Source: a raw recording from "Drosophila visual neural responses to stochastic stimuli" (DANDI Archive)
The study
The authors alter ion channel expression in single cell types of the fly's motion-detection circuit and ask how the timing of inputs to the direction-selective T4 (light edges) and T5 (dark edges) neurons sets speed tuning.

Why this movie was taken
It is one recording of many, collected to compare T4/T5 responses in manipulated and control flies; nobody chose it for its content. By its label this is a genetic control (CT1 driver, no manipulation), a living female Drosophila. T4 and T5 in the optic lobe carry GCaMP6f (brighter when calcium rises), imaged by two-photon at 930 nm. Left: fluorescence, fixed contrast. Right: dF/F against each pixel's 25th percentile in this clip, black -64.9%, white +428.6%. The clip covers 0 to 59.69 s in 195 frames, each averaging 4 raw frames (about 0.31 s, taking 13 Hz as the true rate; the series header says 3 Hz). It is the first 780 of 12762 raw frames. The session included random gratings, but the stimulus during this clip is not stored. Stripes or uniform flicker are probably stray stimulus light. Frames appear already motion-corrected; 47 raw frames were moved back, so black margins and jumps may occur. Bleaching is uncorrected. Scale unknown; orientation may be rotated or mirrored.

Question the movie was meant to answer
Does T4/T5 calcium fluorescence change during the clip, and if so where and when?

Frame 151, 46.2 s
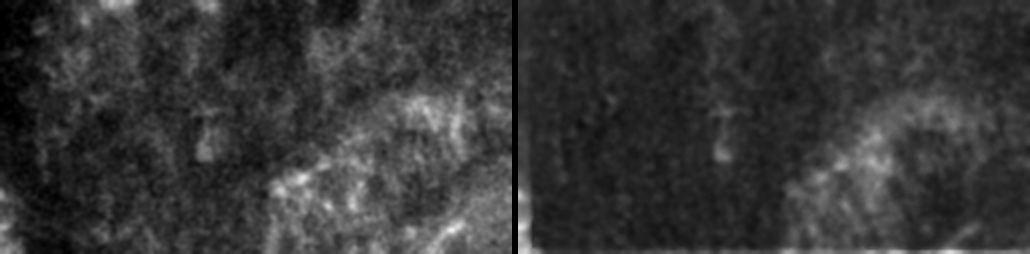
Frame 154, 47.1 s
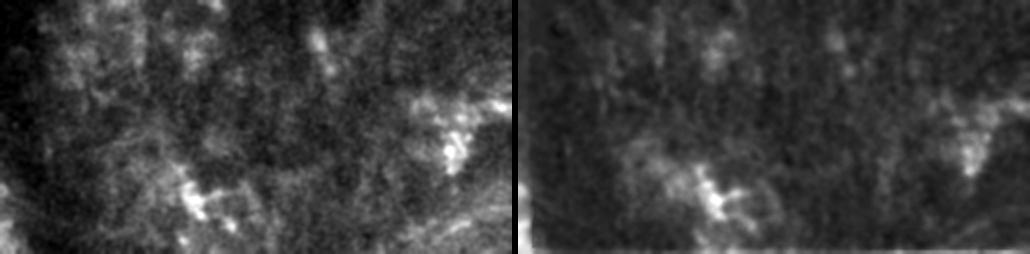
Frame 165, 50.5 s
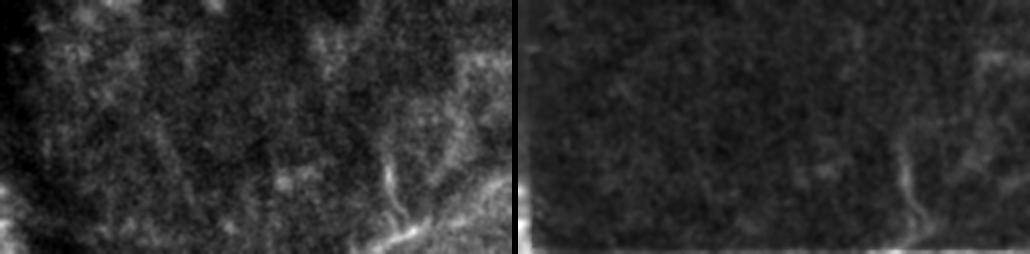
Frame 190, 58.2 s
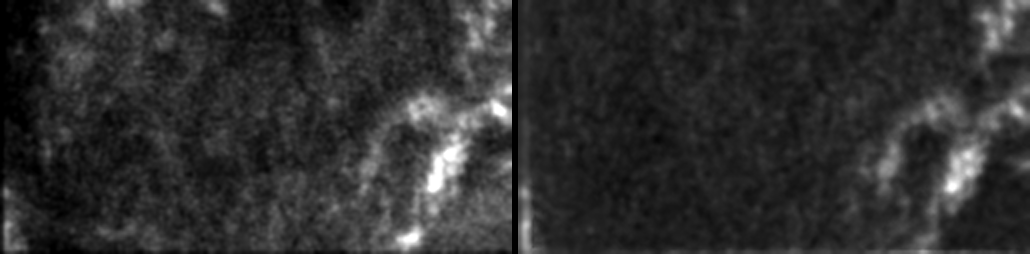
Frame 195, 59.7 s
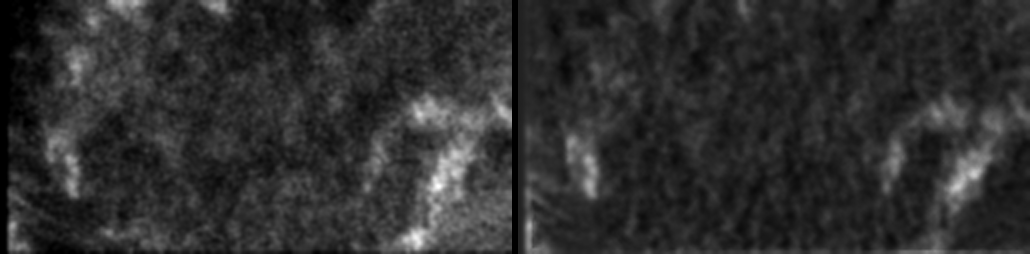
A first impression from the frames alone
The last far-side brightening may be the start of a third wave toward the border corner, cut off by the clip end. Frames and notes: in three bouts, processes near the border rise first and far-side processes follow about 2 s later (border streak 8.6 s then lower edge 11.1 s; chain 21.2 s then lower edge 23.1 s; arch 57.2 s then far-side clumps 59.4 s). In the first two, that far-side start became a wave running back toward the border corner in about 1.5 s. Inference: the local hold and the wave are two phases of one stimulus epoch, such as a pattern appearing and then moving, or two subtypes driven in sequence. If so, the 57 s bout is of the first kind (toward the border corner), not the 33 and 45 s kind. Against it: the 59.4 s group lies higher and further to the side than the earlier starts, and some refocusing is possible.

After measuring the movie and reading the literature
Clip's last flash likely restarts a repeating stimulus
The brightening in the last seconds very probably marks a four-part visual stimulus starting over, because five of six recordings, each with its own subject id, repeat their first response about 48 seconds later, but whether a new wave of activity then follows lies past the end of the clip.

T4 and T5 neurons form a map of visual space, so an edge crossing the screen should light them as a travelling wave. The question was whether the brightening in the last 2.5 s is the start of another such wave.

The tests that fail or are missing come first. Frames after raw frame 780 were not available, so the wave itself cannot be seen. In the main movie the final far-side map does not single out bout 1 (best lag 180, r 0.40, against 0.33 near 158). One of six movies, 15982946, fails the repeat test altogether.

The observation holds. The border arch rises from frame 187 to about 169 % dF/F, and a compact far-side patch reaches 117 % at frame 195 (quiet SDs 3-4 %). Shifting quiet frames cannot produce that patch (41.0 against 84.8 grey levels), though out-of-plane motion is not excluded. The strong far-side signal is one frame. The band between stays quiet, so nothing ran from the border to the far side.

Six of six movies show two waves toward one end and two back, at nearly the same frames. That points to a shared stimulus program. In five of six the border lead-in of the last bout best matches 157-158 frames earlier, four epochs of about 12.1 s. The far-half rise at 194-195 does so in two of six. The clear case is 15982835, where it steps from (100,130) to (189,185) as it did in frames 36-37. In two movies with a later first wave nothing is expected yet, and nothing is seen by frame 195.

So bout 5 very likely repeats bout 1 (0.90), and a third wave toward the corner probably starts here (0.77). Its arrival near 61.2-61.5 s is a prediction. The reader's wider rule, a local hold about 2 s before each such wave, is not supported: bout 2 has a lead-in by threshold in two of six movies, and the bout-1 lag ranges from 4 to 11 frames in the five movies where it was measurable.

Averaging four raw frames cannot create a 48 s repeat across separate recordings, but the excerpt holds only one repeat, so a loop is inferred. The stimulus and the cause of the lead-in are untested.

This is ordinary biology. The nearest paper opened, PMC13211874, starts T4/T5 recordings with ON and OFF edges in four directions to identify cells; retinotopy is in PMC8769539. The source paper could not be opened, and the record does not describe the sequence. What is left is practical: epoch timing can be recovered from activity where no log is stored.

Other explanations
1. A wave toward the far side (33/45 s kind), 0.03: such waves also end near (63,126), but the lower band would light in sequence and stays quiet.
2. Not a loop: a fixed sequence shared by all flies in which epoch 5 only resembles epoch 1, 0.07. One repeat cannot exclude it.
3. Border repeat real, but the far-side patch is an unrelated local response, 0.15: the main movie's far-side map does not single out bout 1.
4. Motion or refocus makes the far-side patch, 0.04: frames 191-195 are slightly disturbed, but shifts of quiet frames cannot reach the signal (41.0 against 84.8). Out-of-plane motion is not excluded by that test.
5. Spontaneous activity, below 0.01: bouts are locked across six of six movies.
6. The reader's general rule, a local hold about 2 s before every toward-corner wave: not supported. By threshold, bout 2 has a lead-in in two of six movies (main, 15982835), and the lag, where measurable in bout 1, is 4, 11, 9, 11 and 7 frames (1.2-3.4 s) in five movies. This meets half of the reader's own refuting condition, that the lag varies widely. Bout 2's lead-in in the main movie also has another pattern (r 0.24-0.31 with bout 5, against 0.67 for bout 1).
(Probabilities are not exclusive.)

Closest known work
Nearest that I opened: PMC13211874. T4/T5 recordings always started with ON and OFF edges moving in four directions, used to pick axon terminals by direction, contrast and location. Same: an identification stimulus at the start of GCaMP6f T4/T5 recordings. Differs: another laboratory, pseudo-random order for later stimuli; no travelling wave or fixed 48 s cycle in the passages read.
PMC8769539 (opened in passages): full-screen edges at 20 deg/s in four directions for identification, and retinotopic tuning maps in the lobula plate, which is why a moving edge should make a wave. Differs: pseudo-random order, per-cell tuning rather than travel of activity.
PMC5047565 (opened in passages): regional activation maps of T4/T5 terminals for grating directions; no travel in time there.
PMC9474608: source paper, could not be opened.
Left as new: only the timing of this unlogged sequence (about 12.1 s epochs, about 48.4 s repeat), which is a property of the experiment rather than of the fly.

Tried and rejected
Results against the reading. Main movie: far-half map best at lag 180 (0.40, against 0.33), single-frame best match frame 50 (0.38, then 35 at 0.36), two-frame rise map ranks lag 158 15 of 165, frames 192-195 best at lag 163 (0.49, against 0.39), and the whole-bout margin is narrow (0.45 against 0.44 at lag 26). 15982946: fails whole-bout, lead-in and late tests and ranks lag 158 37 of 165; only its single frame 195 best matches frame 37 (0.49), and its far rise is within noise (z 1.3). 15982809: lag 158 ranks first but barely (0.28 against 0.27), and single-frame matches do not pick bout 1. 15982796: all margins small.
Abandoned: pooled column slopes of wave timing, because outliers made several fits poor; automatic onset gave no value in 15982809 for bouts 1 and 2, and an implausible 1-frame lag in 15982796 bout 5. Not possible: raw frames after 780, stimulus log.
Processing: each frame averages 4 raw frames, so the far-side peak is raw frames 777-780, and order finer than 0.31 s is lost. Averaging could blur but not create a 48 s repeat across separate recordings. The moved-back frames do leave black margins (33-34, 191) that distort single onsets. The 60 s excerpt holds only one repeat and cuts the predicted wave.

